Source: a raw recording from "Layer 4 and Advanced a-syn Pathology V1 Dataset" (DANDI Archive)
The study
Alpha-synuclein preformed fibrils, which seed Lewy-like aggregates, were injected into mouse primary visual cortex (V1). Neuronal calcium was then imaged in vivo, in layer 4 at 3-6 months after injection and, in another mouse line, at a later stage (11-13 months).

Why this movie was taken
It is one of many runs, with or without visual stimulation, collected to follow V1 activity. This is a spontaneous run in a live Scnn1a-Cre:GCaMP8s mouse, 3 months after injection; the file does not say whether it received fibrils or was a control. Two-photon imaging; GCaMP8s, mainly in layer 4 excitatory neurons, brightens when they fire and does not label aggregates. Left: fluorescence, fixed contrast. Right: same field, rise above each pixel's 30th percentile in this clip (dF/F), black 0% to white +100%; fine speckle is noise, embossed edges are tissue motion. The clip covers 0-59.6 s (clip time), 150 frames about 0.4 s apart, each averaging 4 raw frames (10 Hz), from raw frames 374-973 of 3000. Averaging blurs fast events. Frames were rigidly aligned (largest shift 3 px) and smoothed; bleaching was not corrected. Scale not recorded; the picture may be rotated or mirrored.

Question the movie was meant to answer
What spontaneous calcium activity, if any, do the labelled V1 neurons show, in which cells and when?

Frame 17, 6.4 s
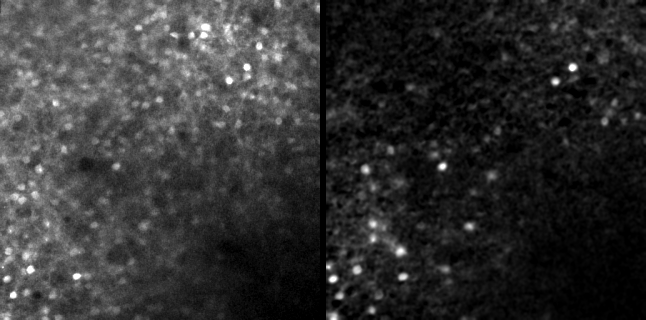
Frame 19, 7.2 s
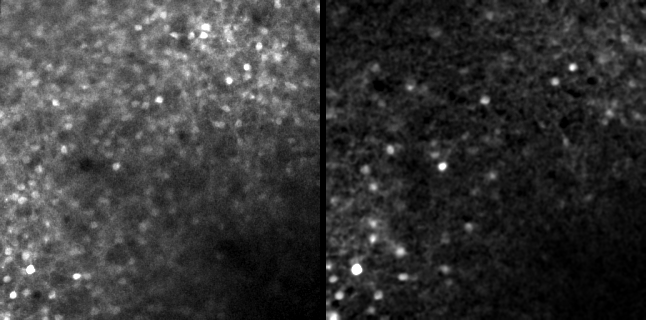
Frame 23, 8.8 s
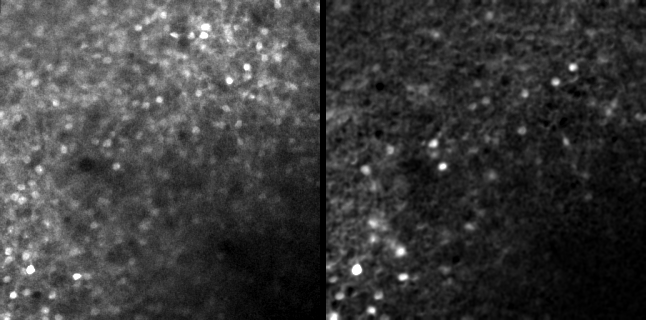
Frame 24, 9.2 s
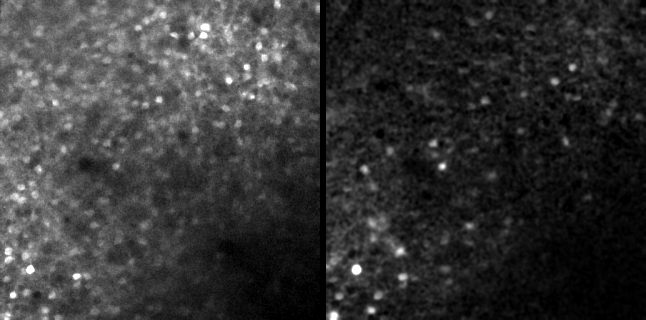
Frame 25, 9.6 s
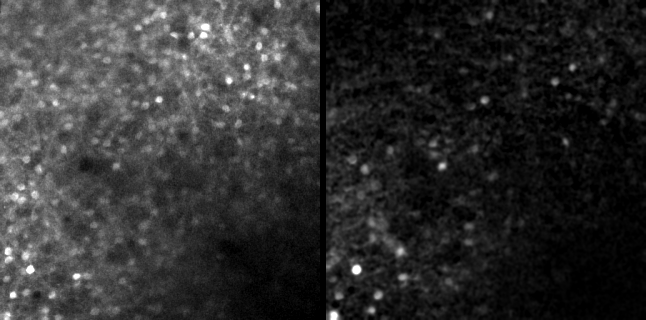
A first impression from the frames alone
The haloed hotspot at 46.8 s lies on a member of the trio active 40 s earlier. Seen: the bright spot with diffuse halo at 46.8 s sits, in the close-up, at the position of one of the three neighbours active at 5.6-9.6 s, which also had diffuse signal around it. At 46.8 s weak blobs also appear at the position of another trio member and of a nearby early-active soma; the remaining member is not clear. The notes did not link the two events. Inference: a local group, with its surrounding processes, may be partly reactivated after a long silence. A shared focus change that brings out-of-focus cells into view could do the same.

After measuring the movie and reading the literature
Two of three neighbouring spots re-brighten 40 s later
Two of three neighbouring spots of calcium signal in one mouse's visual cortex, one with a faint halo, brightened early in the minute and again together once about 40 seconds later, during a weaker regional rise in activity, while the third spot stayed dark.

What cannot be tested comes first: whether the reactivation recurs beyond this clip, what caused it, and whether fibrils matter. The supplied frames hold one late event, no behaviour is stored, and treatment is not stated.

What is seen: 2 of 3 trio members brighten again. The haloed spot at 46.8 s is the same spot, A, as in the early bout; its fitted centre moved 0.6 px. It was near baseline from about frame 50 to 115, apart from a small bump near frame 97, and rose to 0.73 dF/F at frame 118, of which 0.52 survives subtraction of its surround. C returned at about a third of its early strength, faint and broad. B, 15 px from A and comparably bright early, did not return. Soma D rose weakly with a displaced centroid, so motion may contribute.

Lateral motion does not explain A, and C only just exceeds the 99th percentile of local points. Focus is less likely: a blur term is ordinary at frame 118, but there is no z-record and the term was not calibrated.

The event is part of a wider one. Of 52 early-active elements, 12 rise at frame 118, against 14 of 305 others. This survives distance stratification (p = 0.0003), removal of A, C and D (9 of 49; p = 0.004), all thresholds tried, and adjustment for later activity. Against a replay, 40 of 52 did not return and 14 of 26 responders were new; 2 of 20 other frames also show nominal enrichment; and A and C do not clearly join the seven smaller regional peaks. The inferred reading is a second, weaker population event that partly re-recruited early-active elements while regional neuropil brightened. The halo grades smoothly into that rise.

One detail exceeds this. A and C fluctuate together early (r = 0.53, 99.6th percentile of pairs) and B with neither. But (144,225) correlates equally and stays silent at frame 118, A and C are anticorrelated at other late times (-0.40), and neither shows a transient in the one same-plane grating movie, where the measure does find D and E. A dedicated pair, or two parts of one neuron, is unproven.

Four-frame averaging could not make this transient but hides order between A and C; the excerpt limits the claim to one recurrence.

The nearest opened paper, PMC8376248, shows partly preserved ensembles reactivating in mouse visual cortex; coherent V1 neuropil is also known (PMC5519560). Only the layer and this pair would be new, and neither is established. No source paper was found. This is an ordinary instance.

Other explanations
1. A specific A-C link: micro-assembly or parts of one neuron (about 12%). FOR: in frames 1-48, frame-to-frame changes of A and C correlate 0.53 after removing the regional signal (99.6th percentile of 1,326 pairs; circular-shift maximum 0.29); Spearman 0.50; 0.38 without the three strongest frames and 0.27 without five. B follows neither (-0.09, 0.01). Seed maps of A and C pick out each other. AGAINST: (144,225) correlates equally with both (0.52 each) yet is silent at frame 118. Outside frames 115-124, A and C correlate -0.40 late in the clip. There is 1 late event; its circular-shift p = 0.03 is nominal, and 5.6% of 126 early-active pairs <50 px apart do as well. 0 of 1 repeat in gratings. Continuity of the faint streak between them is not established.
2. Focus shift exposing out-of-plane cells (about 8%). FOR: lateral jitter of about 0.5 px around frames 116-133, image correlation falls to 0.916 at frame 118 (it also falls in the early bout, when many cells are active), and no z-signal is stored. AGAINST: the blur coefficient at frame 118 is ordinary in all four tiles (-0.06 to 0.07) and largest at frame 126, when A is near baseline. Not validated against a known z-shift, so small axial movement is not excluded.
3. Neuropil contamination alone: explains B's apparent rise; about 2% for A, and somewhat likelier for the broad, faint C signal.
4. Lateral-motion edges: not A; may contribute to D; C only just passes the 99th percentile of local points.
5. Generally excitable cells: not favoured, since mean late activity of early-active elements is no higher (2.9 v 4.1 frames; medians 1.5 v 1.0), and the adjusted odds ratio holds.
6. Fibril effect: cannot be tested, treatment not stated.

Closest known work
NEAREST, PMC8376248 (passages opened): ensembles in layer 2/3 of awake mouse visual cortex, in spontaneous and evoked activity, are active more than in shuffled data within a session and are reactivated over days to weeks, only partly preserving members. Same: spontaneous, partial reactivation of coactive cells. Differs: many events and mice with shuffles; here 1 late event in 1 clip, mainly layer 4, possibly fibril-injected. What is left as new: only the layer and this particular A-C pair, neither established as a phenomenon.
PMC5519560 (passages opened): V1 layer 2/3 neuropil is coherent over at least 200 um and contaminates somata. Supports the halo reading; grating-evoked.
PMC8643497 (passages opened): striatal fibrils raised spontaneous activity in layer 2/3 somatosensory cortex, and pairwise correlation during whisking but not stationary epochs. Different area, layer and time; no such recurrence in the passages read.
PMC7224697 (abstract opening only): population coupling differs between cortical neurons.
PMC5823956 (abstract opening only): out-of-focus neuropil light contaminates ROIs.

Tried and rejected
Three-member reactivation: B fails. A as a generally population-coupled cell: outside frames 115-124 its correlation with the regional signal is -0.14 (9th percentile). Early-active cells being simply more active later: not so. Late seed maps were dominated by noise and motion stripes for B and were not used. A crude raised-surround detector scored 1 event in this movie (A) and 0, 14, 15 and 4 in the others; those detections were not inspected by eye, and the grey-level conversion was approximate, so it is weak evidence that haloed spots are ordinary. 
RAW DATA: four-frame averaging (0.4 s) cannot create A's roughly 2 s transient but hides A-C order and sub-frame motion, and can inflate zero-lag correlation. The clip's 30th-percentile baseline scales dF/F but does not create the event, which is in the left panel too. The excerpt (20% of the recording) is why there is only one late event, and 'after a long silence' holds only within it; frames 1-373 and 974-3000 were not all available.

